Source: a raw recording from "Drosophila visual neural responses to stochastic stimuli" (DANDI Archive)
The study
The authors alter ion channel expression in single neuron types of the fly motion-detection circuit and ask how the timing of excitatory and inhibitory inputs relates to the speed tuning of the direction-selective T4 (light edge) and T5 (dark edge) cells. Tm3 is one of the excitatory medulla inputs to T4.

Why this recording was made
To record visual responses of Tm3 in a female fly with RNAi against the potassium channel slowpoke in Tm3; the collection also has cacophony (calcium channel) RNAi and control flies. One grey panel shows two-photon fluorescence (930 nm excitation) of Tm3 axons in the optic lobe of a living fly. The sensor is GCaMP6f, brighter when calcium rises. The clip is raw frames 7241-8020 of 11577, 4 averaged per movie frame, so about 0.31 s per frame from 0 to 59.69 s at the stated 13 Hz (the series header says 3 Hz, taken to be an error). Averaging can hide fast changes. Smoothing is 1 px and contrast is fixed. Frames appear already motion-corrected, which can leave black margins and jumps; bleaching is uncorrected. Stripes or uniform flicker are probably stray stimulus light. Visual stimuli were used, but what was shown and when is not stored. Scale is not recorded; orientation may be rotated or mirrored.

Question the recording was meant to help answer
How does calcium in Tm3 axons vary over time during visual stimulation when slowpoke is targeted by RNAi, and where in the field?

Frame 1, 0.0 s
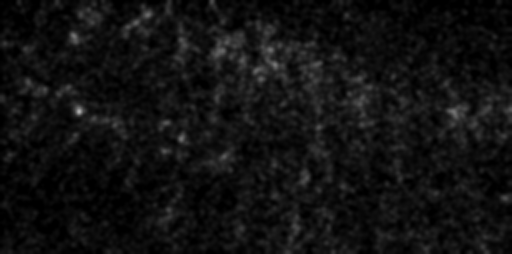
Tm3 neurons carry brightness increases through the fly's medulla. In other work, light hyperpolarises the lamina neuron L1 and the glutamate reaching Tm3's outer arbors falls, while Tm3 calcium rises. That switch is not one synapse alone: GABA receptors contribute, and cells below L1 still respond when they individually lose the glutamate-gated channel (PMC6845231). Depolarised Tm3 admits calcium through channels such as cacophony and releases acetylcholine, probably exciting T4 dendrites in medulla layer 10 (PMC5435463). T4 compares such excitation with inhibition arriving at a different time, so the duration of Tm3's signal should influence T4's speed tuning. Slowpoke, a potassium channel opened by calcium and depolarisation, normally helps repolarise the membrane. Its knockdown might therefore broaden or enlarge Tm3 calcium signals, although other channels may compensate; this clip has no control to test that.

At this moment most of the Tm3 arbors are dim, so GCaMP6f reports little calcium above the noise. A loose, broken band of brighter patches crosses the tissue, probably terminals from neighbouring columns within one layer, with faint thin processes and a few bright puncta beside it. The puncta could be varicosities with higher calcium, or simply more sensor or better focus. One frame cannot separate resting fluorescence from a response, and the stimulus at this time is unknown, so this serves only as a provisional baseline.

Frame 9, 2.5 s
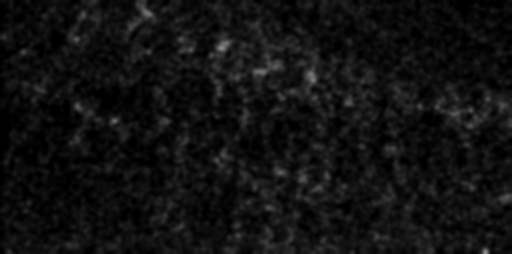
Tm3 calcium shows no sustained rise or fall over these 2.5 s. The same band of probable terminals returns in each frame, along with the fainter string of varicosities beside it, which strengthens the view that these are stable arbors seen by their resting GCaMP6f fluorescence. Thin processes leave the band roughly at right angles and come and go from view. They are probably axon segments running along the columns, near the detection limit.

Individual terminals flicker: one patch in the middle of the band is brightest around 1.2 s and weaker by 1.5 s, while the punctum that stood out at the start has faded. GCaMP6f can rise and decay within a few hundred milliseconds, so a brief local calcium transient is possible, but changes of similar size occur elsewhere between neighbouring frames, and photon noise or small focus shifts could produce them. Nothing here indicates a shared response across columns, or prolonged calcium from losing slowpoke.

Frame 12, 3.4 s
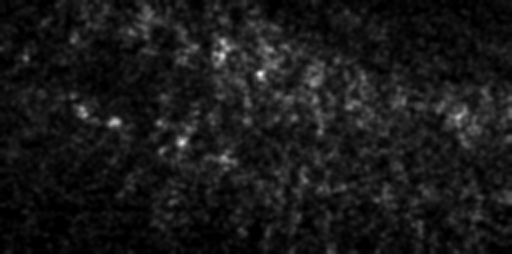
Tm3 axons now probably share a calcium rise, the first plausible response across columns in this clip. Between 2.5 and 2.8 s, the band of terminals, the string of varicosities beside it and the thin processes between and beyond them all brighten within one averaged frame. The signal stays high at 3.1 s, then falls by 3.4 s without fully returning to the 2.5 s level. A beaded process running from the band stands out at 2.8 s, supporting the view that these are axons along the columns.

A brightness increase over much of the visual field could do this, by relieving many Tm3 cells of inhibition together and opening their calcium channels. The dark tissue outside the arbors also doubles in brightness at 2.8 s, so stray stimulus light probably contributes. It is too small a gain to explain the terminals, which roughly double above that background, and they stay high at 3.1 s when the surrounding tissue has largely darkened again. A brief focus shift remains possible. The slower fall mixes calcium clearance, GCaMP6f decay and any lasting depolarisation, so it cannot show a slowpoke effect.

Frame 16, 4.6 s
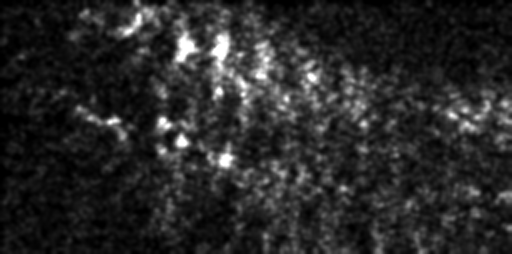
Tm3 terminals now take up calcium again, more strongly than in the first probable response. That response had only partly ended: by 3.7 to 4.0 s most terminals had dimmed, but the mid-band and far-end ones stayed above their early level, so some calcium, or continued weak drive, carried over. A modest rise at 4.3 s then steepened by 4.6 s, when neighbouring terminals, axons and the inner varicosities brightened together, to about three and a half times resting brightness across the band.

The patches keep their positions, and the dark tissue beyond the band barely changes, so calcium influx through depolarisation-opened channels is more likely than stray light or a large focus shift. The two layers rising together would fit depolarisation spreading through the same columnar cells, with a process trailing from one terminal toward the string.

The response is uneven: a few adjacent terminals gain most, while those at the far end of the band gain less. Their columns may see a brighter or earlier part of the stimulus, but sensor level or focus could also differ. Repeated rises suggest stimulus-driven activity, though its timing is unknown.

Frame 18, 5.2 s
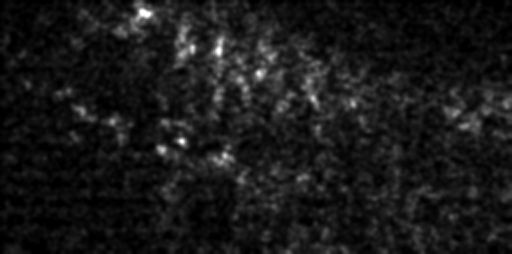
Most Tm3 terminals are now clearing the calcium from their second, larger rise, though the outermost near-end terminal reached its peak one frame after the rest. Between 4.6 and 4.9 s that terminal is still brightening while the middle columns, their axons and the inner varicosities have begun to fall. By 5.2 s the band has lost more than half of its rise, leaving compact bright cores and faint beaded processes. Depolarisation has probably ended, either because local brightness fell or because the pathway adapted; in other work Tm3 responds only transiently to a maintained light step (PMC6845231). Calcium channels would then close while buffers, pumps and exchangers lower free calcium.

The near-end terminal is still well above rest at 5.2 s, as expected if its column was driven later or longer. Parts of the varicosity string dim slightly ahead of the main terminals, but their puncta smear at 4.9 s and sharpen again at 5.2 s, so slight tissue movement could create that order.

The band remains at about twice its resting brightness, so recovery is quick but incomplete. Nothing yet separates a slowpoke effect from the stimulus and the sensor's own decay.

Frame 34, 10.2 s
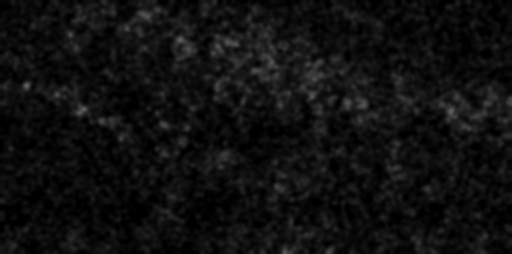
Tm3 axons finish clearing calcium and then stay near rest, with no further shared rise in the frames sampled here. Most of the band has dimmed by 6.2 s. The terminal at its near end and one punctum in the string remain brighter than their neighbours, then fade by 6.8 to 7.7 s. This supports the uneven recovery noted earlier: those sites may have been driven harder or longer, or clear calcium more slowly.

The outer stretch of the varicosity string behaves differently. One varicosity stands out at 6.8 s, and several neighbours brighten at 8.6 and 9.2 s while the inner stretch stays dim. A small local calcium rise in a few columns is possible, but a slight focus shift could also do this.

By 10.2 s nearly all arbors are dim, probably because the stimulus no longer excites these columns. Any slowpoke loss has left no plateau of calcium lasting seconds, though a subtler prolongation could escape detection.

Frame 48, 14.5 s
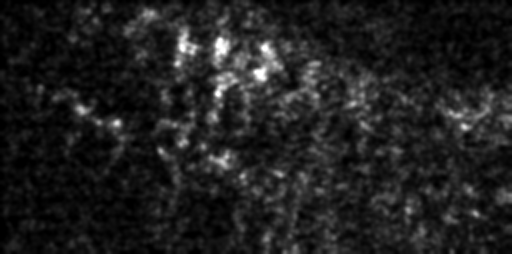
Tm3 terminals take up calcium again, about ten seconds after their last large shared rise. From 10.2 to 13.8 s the arbors stay near rest, with only small, inconsistent flickers. By 14.5 s three neighbouring terminals in the band are bright, and the beaded processes beneath them and a patch of the second layer have brightened too. Their regular spacing suggests adjacent columns, and involvement along their depth fits depolarisation opening calcium channels throughout each axon.

Terminals farther along the band gain less, as in the 4.6 s rise. A local brightness increase, or an edge reaching those columns first, could produce this; so could differences in sensor level or focal depth. The nearby dark tissue changes little, which again argues against stray light alone.

Slowpoke-targeted Tm3 cells thus stay quiet for seconds and still respond strongly, so knockdown has not made them continuously active. Whether this rise lasts unusually long is not yet visible.

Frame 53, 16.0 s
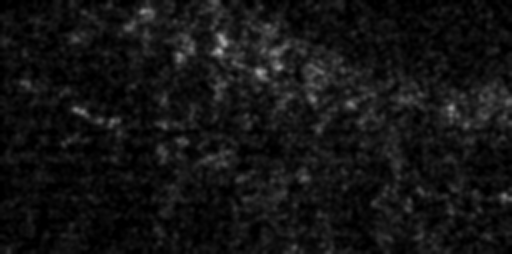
Tm3 terminals reach the peak of this third large rise and then clear the calcium over roughly a second. At 14.8 s the same group of neighbouring terminals is brightest, and the beaded axon stretches beneath them and their second-layer patches are bright too, supporting depolarisation along the depth of each column. More than half of the fall comes by 15.4 s, as calcium channels probably close and pumps and buffers lower free calcium. A dim remainder persists at 15.7 s and is mostly gone by 16.0 s.

The main second-layer patch, the middle terminal and the axon between them fade together: each has lost about half of its rise by 15.4 s. Both layers of these cells therefore seem to clear calcium at a similar pace, as expected if one depolarisation ends along the whole axon, although the middle terminal keeps a slightly longer faint tail. The partial rebrightening of one terminal at 15.7 s is within flicker.

This decay resembles the second response, so Tm3 recovers repeatably despite slowpoke RNAi. Without stimulus timing or a control, a modest prolongation cannot be excluded.

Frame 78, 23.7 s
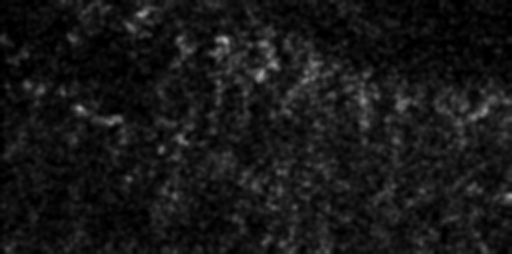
Tm3 terminals produce a fourth calcium rise after about five seconds near rest, and have largely recovered from it by now. From 17.2 to 21.2 s the arbors stay dim. Terminals in the middle of the band brighten at 21.5 to 21.8 s and stay raised, unevenly, until about 23.1 s, with the largest signal near 22.8 s. A beaded axon beneath one of them and the second-layer patch rise too, which again fits depolarisation opening calcium channels along the depth of a column.

The rise is weak, roughly half the size of the one near 14.8 s, but it lasts longer, about a second and a half. Weak or repeated brightening, rather than one strong step, could produce that shape. The near-end neighbour that was among the brightest terminals in the last response barely joins, and the far end gains only a little, so this drive probably favoured the mid-band columns.

By 23.4 to 23.7 s the terminals have dimmed, though faint processes remain visible, perhaps from residual calcium. The uneven spacing of the rises would suit an irregular stimulus, but that is a guess. Slowpoke RNAi still leaves no lasting calcium plateau.

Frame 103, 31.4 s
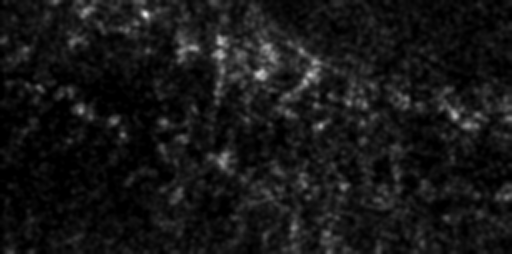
Tm3 axons load calcium twice more in this interval, with a quiet spell of a few seconds between. By 24.9 s much of the band has brightened, especially a column used in earlier responses, together with the second-layer patch beneath it. Since terminals had dimmed at 23.7 s, this is probably a fresh depolarisation soon after the fourth, so those cells had not become unresponsive. The outer varicosity string gains little, perhaps because its columns view a part of the scene that did not brighten.

By 26.2 s most of this calcium has cleared, and the arbors stay dim to 30.2 s. At 31.4 s the same column lights up again from its terminal down a beaded axon, with a second-layer patch roughly in line below, which strengthens the case for depolarisation along single columnar cells. An oblique process and far-end terminals brighten too. Their unusual crispness may partly reflect steadier tissue or better focus. Slowpoke-targeted cells still return to rest between responses.

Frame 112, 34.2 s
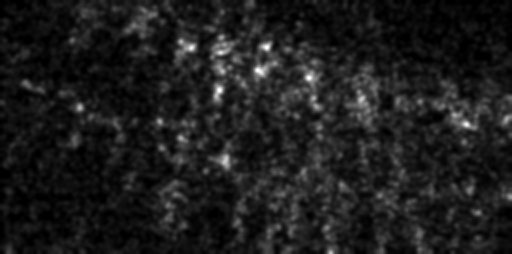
Tm3 terminals begin another, steeper calcium rise at 34.2 s, after a weak one near 32.9 s. The 31.4 s signal fades by 31.7 to 32.0 s but does not go fully quiet. From 32.3 to 33.2 s the middle columns and the far end are raised together, about as much as at 31.4 s, and the outer varicosities are clearest at 33.2 s. Most of that is gone by 33.5 s. Weak, renewed drive probably admitted a little calcium over about a second, although part of the gain comes as the surrounding tissue also lightens.

Within one averaged frame after 33.8 s, several neighbouring terminals brighten, along with a spot farther down the active column's axon, the second-layer patch below it and some far-end terminals. This fits renewed depolarisation across several columns. The tissue beyond the band stays dark this time, but slight movement may be reshaping individual spots.

The outermost near-end terminal and the outer varicosities have not brightened at 34.2 s, so their columns are driven later, or not at all. The oblique process seen at 31.4 s vanishes by 32.0 s and only faintly returns, so focus probably contributed to its crispness.

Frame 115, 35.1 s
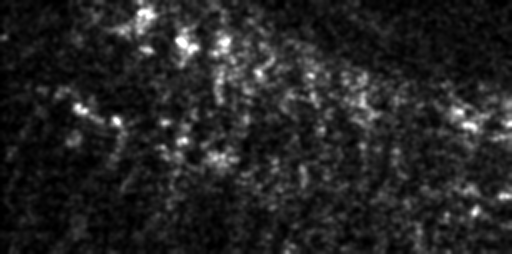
Tm3 cells across nearly the whole band complete the calcium rise that began at 34.2 s, the strongest and most widespread so far. By 34.5 s terminals from the near end to the far end are bright, along with beaded axons and second-layer patches, and the band stands at about four times its resting brightness. This breadth suggests many columns lost inhibition together, perhaps through a brightness increase over much of their visual field.

The timing is uneven. The middle columns' axons and second-layer patch are strongest at 34.5 s, whereas the near-end terminal and outer varicosity string, quiet at 34.2 s, peak at 34.8 to 35.1 s. An edge sweeping across columns could cause this lag, and the near-end terminal also peaked late in the second response, but slight tissue movement reshapes these spots.

By 35.1 s the middle axons and the far half of the band have lost about half or more of their rise. The near-end and mid-band terminals and the string keep most of theirs, so clearance has begun but is far from complete.

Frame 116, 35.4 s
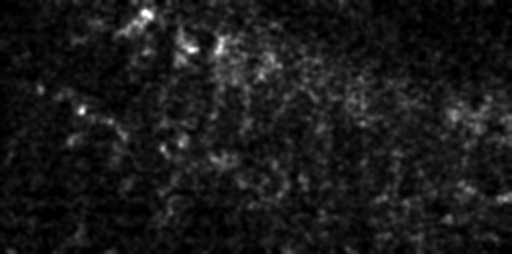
Tm3 axons clear most of the calcium left from the broad response, within about a second of its peak. In the middle columns, the beaded axon that was continuous at 35.1 s breaks into faint spots, the second-layer patches weaken, and the far-end terminals lose their bright cores. Calcium channels have probably closed there, leaving buffers, pumps and exchangers to lower free calcium, with GCaMP6f's own decay adding to the tail.

The near-end terminal keeps a bright core, two neighbours keep smaller ones, and one varicosity in the outer string persists while the next fades. The near-end terminal and string also peaked late, so later drive could explain their slower recovery, but more sensor or better focus there would leave a similar remainder. Some spots also change shape, so slight tissue movement may contribute.

Slowpoke-targeted cells again show no plateau across columns, though a modest prolongation cannot be judged without a control.

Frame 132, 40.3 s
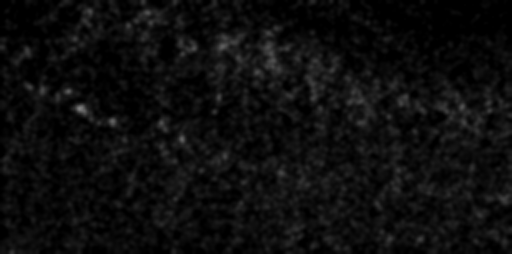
Tm3 axons finish clearing the broad response and then stay near rest for about four seconds. By 36.3 s the near-end terminal and its two neighbours have lost the bright cores they kept at 35.4 s, so their slower recovery lasted at most about another second. Pumps and exchangers have probably brought free calcium near baseline, while restored inhibition would keep calcium channels mostly closed. The middle column's terminal and axon brighten faintly at 37.8 s, but the change is within flicker.

One varicosity in the outer string remains visible in every frame through 40.3 s. It had dropped to less than half of its response brightness by 35.7 s, so it did carry a late calcium signal and clear it. Its remaining visibility points instead to more sensor, better focus or higher resting calcium there.

The tissue beyond the arbors is also darker at 40.3 s, so that last dimming need not be calcium loss. Slowpoke-targeted cells again hold no sustained calcium plateau.

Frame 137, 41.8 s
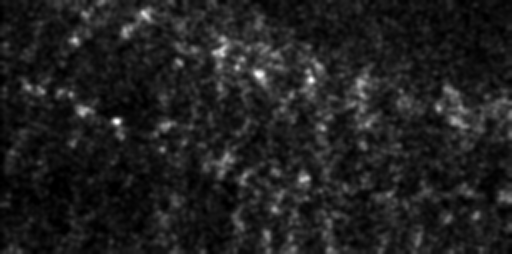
Tm3 axons in many columns take up calcium together at 41.8 s, ending roughly five seconds near rest. From 40.6 to 41.5 s, terminals in the middle of the band are only slightly and unsteadily brighter, so any early drive was weak. Within one further averaged frame, compact cores brighten in several mid-band columns and the outermost near-end terminal, along with far-end terminals, second-layer patches and beaded processes deeper in the tissue. This again suggests many columns losing inhibition together, with depolarisation opening calcium channels along each axon. The rise is only about a quarter the size of the 34 s response, and the near-end terminal next to the middle columns does not join it.

In the outer string, the varicosity that had stayed visible through the quiet period gains somewhat less than its neighbour, which becomes the brightest. Both therefore probably respond, with the persistent one starting from a higher resting level.

The tissue beyond the band roughly doubles in brightness at the same time, so stray stimulus light may supply part of the rise, but it would not favour individual terminals. Recovery is not yet visible, so this response's duration is unknown.

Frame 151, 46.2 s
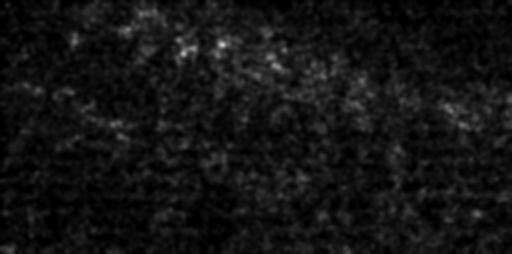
Tm3 axons clear the 41.8 s response within about 0.7 s, then load calcium again across many columns and recover by 46.2 s. By 42.2 to 42.5 s most terminals and deeper processes are dim, so calcium channels had probably closed before renewed drive. Terminals and beaded axons are brighter by 43.1 s, and the middle terminal and one outer varicosity are strongest at 44.0 s. The main second-layer patch and the outermost near-end terminal follow, peaking at 44.9 s and still bright at 45.2 s, when the string and much of the middle band have faded.

The near-end terminal has now lagged the middle columns in three strong episodes. A stimulus that repeatedly reaches its column last could do this, as could slower local calcium handling; focus changes are a weaker explanation because its neighbours keep their shape. The outer string, late in the 34 s response, peaks with the middle columns here, so its delay is not fixed.

This elevation is modest but spans about two and a half seconds. The fast recovery just before it suggests longer or repeated drive rather than a slowpoke effect. At 46.2 s two terminals between the near end and the middle keep small cores.

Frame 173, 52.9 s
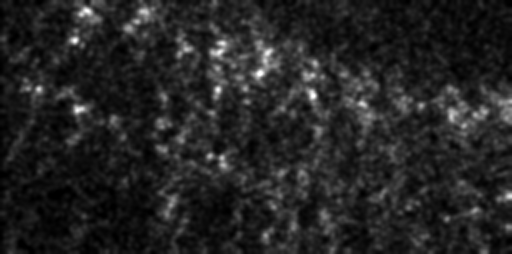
Tm3 axons take up calcium across nearly the whole field by 52.9 s, after about four seconds near rest and one weak, brief response. The terminals that kept small cores at 46.2 s lose them by 47.4 to 48.3 s, so residual calcium cleared there too. Mid-band terminals then brighten slightly from 50.8 s, and at 51.1 to 51.4 s the middle columns, far-end terminals, inner varicosities and second-layer patch rise together before most fade at 51.7 s. The surrounding tissue darkens slightly over those frames, so this is probably a small calcium entry rather than stray light.

The larger rise begins at 52.6 s and is about twice resting brightness by 52.9 s. Terminals from both ends of the band, varicosities in the outer string, second-layer patches and deeper processes are then bright together. Bright beads below two mid-band terminals support depolarisation opening calcium channels along individual axons. Such breadth suggests many columns losing inhibition at once, perhaps to a wide brightness increase. The surrounding tissue lightens too, so stray light may add a little, but it would not create compact cores.

Slowpoke-targeted cells thus remain responsive late in the clip. Decay is not yet visible.

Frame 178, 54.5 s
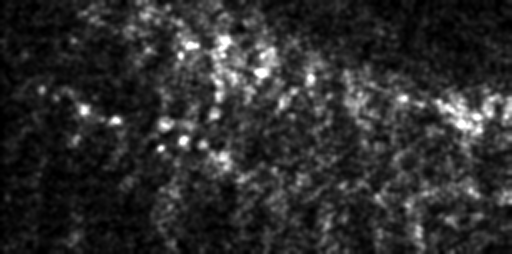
Tm3 axons clear only part of the 52.9 s response before loading calcium again, to a level about twice as high, by 54.5 s. At 53.8 s the outermost near-end terminal, one mid-band terminal and the second-layer patch have fallen most of the way to rest. The middle, farther mid-band and far-end terminals still hold most of their earlier rise. Clearance therefore differs between columns, or some columns kept being driven, and the next depolarisation adds to calcium that is still raised. One outer varicosity is bright from 52.6 s, strongest at 53.2 s, and declines afterwards, so it belongs to this first response.

The new rise is staged: mid-band terminals, a beaded axon, the second-layer patch and inner varicosities brighten at 54.2 s, and far-end terminals gain most of theirs by 54.5 s. An edge crossing the columns could produce that order, as could a weaker early drive at the far end. Near-end terminals are rising too, the inner one strongly, while the outermost has only regained its 52.9 s level.

The tissue beyond the band changes little over these last frames, arguing against stray light. The peak may lie ahead.

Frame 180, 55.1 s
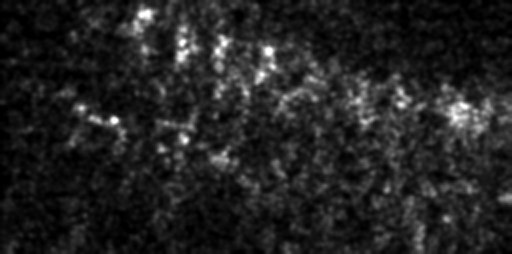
Tm3 axons pass the peak of this response and begin clearing calcium, while the outermost near-end terminal keeps rising. Most of the band and the second-layer patches are still bright at 54.8 s, when the far-end cluster is about as strong as at 54.5 s. By 55.1 s that cluster, the second-layer patches and deeper processes have dimmed. Calcium channels there are probably closing while pumps and buffers take over.

The near-end terminals run later: the inner one peaks at 54.8 s and the outermost gains a compact core and peaks at 55.1 s, roughly half a second after the middle columns. It also lagged in the 4.6, 34 and 44 s responses, so an edge that tends to reach its column last, or slower calcium handling at that site, are both plausible. However, spots have changed shape, and an arched process and the links between varicosities have sharpened as their beads faded, so a small focus shift may contribute.

With fainter haze between them, the remaining terminals stand out as regularly spaced columns. Recovery is incomplete.

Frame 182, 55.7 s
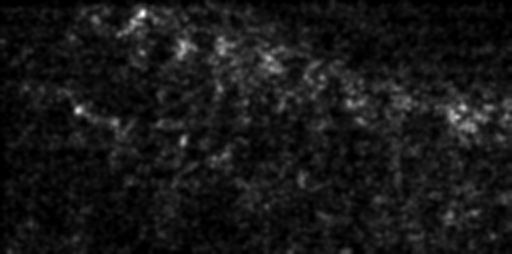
Tm3 axons clear most of the calcium from this response within about 0.6 s, fastest in the middle columns. Their terminals lose their bright cores by 55.4 s, while the beaded axons and second-layer patches weaken and are fainter still by 55.7 s. Depolarisation has probably ended, leaving buffers, pumps and exchangers to lower free calcium.

Recovery is slower at both ends of the band. The far-end cluster declines in steps from its 54.8 s peak: it still has a strong core at 55.4 s and fades clearly only by 55.7 s. The outermost near-end terminal, which peaked last, falls from 55.1 s but keeps a core, as expected if it was driven later. It also becomes elongated while the arched process fragments, so a slight focus shift probably adds to these differences. In the outer string, one bead dims and then returns, which is within flicker.

Slowpoke-targeted axons again hold no plateau across columns, even after two overlapping responses.

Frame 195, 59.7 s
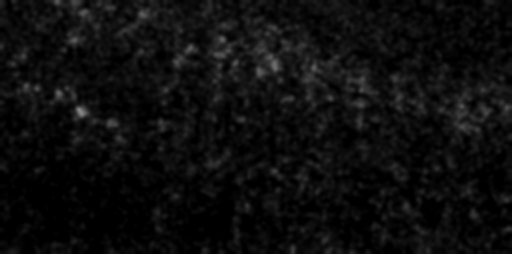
Tm3 axons finish clearing the last response and stay near rest to the end of the clip, with no further shared rise. The outermost near-end terminal and the far-end cluster, which recovered slowest, lose most of their remaining brightness by 56.9 s. Their extra calcium therefore lasted only about another second, as expected if they were driven later. A thin process trailing from the far-end cluster at 56.3 s is probably its axon. Fainter cores persist there until 58.5 s, close to resting fluorescence.

In the outer string, different beads stand out at 58.5 and 59.1 s while the band stays dim. At 59.4 s the varicosity that is usually visible flashes for one frame, about as bright as in the strongest responses, then drops back. A brief calcium transient confined to that site is possible, but nothing across the band joins it, so a small focus or movement change is as likely. The surrounding tissue is also darker at 59.7 s, so that final dimming need not be calcium loss.

Across the minute, slowpoke-targeted axons repeatedly load calcium across columns and usually recover within a second or two. Whether knockdown lengthens that recovery needs stimulus timing and control flies.

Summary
In other work, a brightness increase lowers glutamate release onto Tm3 and, together with GABA-dependent steps, makes Tm3 calcium rise (PMC6845231); its terminals probably excite T4. Slowpoke would normally help repolarise the cell. Here Tm3 axons held stable, dim resting fluorescence broken by repeated calcium rises, which GCaMP6f reported across a band of terminals and often also in a second layer and the beaded axons between.

The strongest responses peaked at 4.6–4.9, 14.8, 34.5–34.8 and 54.5–54.8 s, at about three to four times resting brightness. Weaker ones came at 2.8–3.1, 21.5–23.1, 24.3–25.2, 31.1–31.4, 32.3–33.2, 41.8, 43.1–45.5, 51.1–51.4 and 52.6–53.8 s; the last ran into the 54 s response. The 34 and 54 s responses spanned nearly the whole band, while the 14.8 s response favoured a few neighbouring columns. After the strong peaks half of the rise was gone in roughly 0.5–0.7 s and nearly all within about two seconds, presumably as channels closed and buffers, pumps and exchangers lowered calcium. Quiet periods, such as 16.6–21.2 and 36.6–41.2 s, separated responses. Terminals kept their positions and much the same resting brightness throughout, so no lasting calcium load built up.

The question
The movie answers this partly. It shows when and where calcium changed: irregular rises, mostly strongest in mid-band terminals, with variable participation by both ends, the outer varicosity string and the second layer. Frames at 4.6, 14.5, 34.5–34.8, 41.8, 52.9 and 54.5 s show rises; 5.2, 16.0, 35.4 and 55.7 s show recovery; 10.2 and 59.7 s show near-rest. Slowpoke-targeted axons stayed responsive and showed no plateau lasting many seconds. Whether knockdown enlarged or prolonged responses is not answered: stimulus timing and knockdown efficiency are missing, and averaging, noise, focus shifts and fluctuating background light limit timing. In one clip from a control fly, an isolated response lost half its rise in about 0.65 s and another lasted over four seconds. Long elevations therefore do not by themselves indicate lost slowpoke.

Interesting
First, the outermost near-end terminal peaked after the middle columns in four episodes (4.9 against 4.6 s, 34.8 against 34.5 s, 44.9 against 44.0 s, 55.1 against 54.5 s) but not at 14.8 or 52.9 s. Edges may often have reached its column last, or it may handle calcium more slowly. I am moderately confident of the lag, not of its cause; mapping receptive fields with edges in several directions, while tracking focus, would test it.

Second, the 54 s response grew on an incomplete recovery. By 53.8 s some columns were nearly back to rest while the middle and far-end terminals held most of their rise, yet all then climbed higher than at 52.9 s. Tm3 may adapt little over about a second, or the second stimulus was stronger. Paired flashes at varied intervals in knockdown and control flies would test this.

Third, the recovery half-time here, roughly 0.5–0.7 s, resembles that of the single control response. GCaMP6f decay and the stimulus may hide a smaller slowpoke effect, and one control fly is too few, so confidence is low. The same flash shown to several flies of each genotype, imaged without averaging, would settle it.

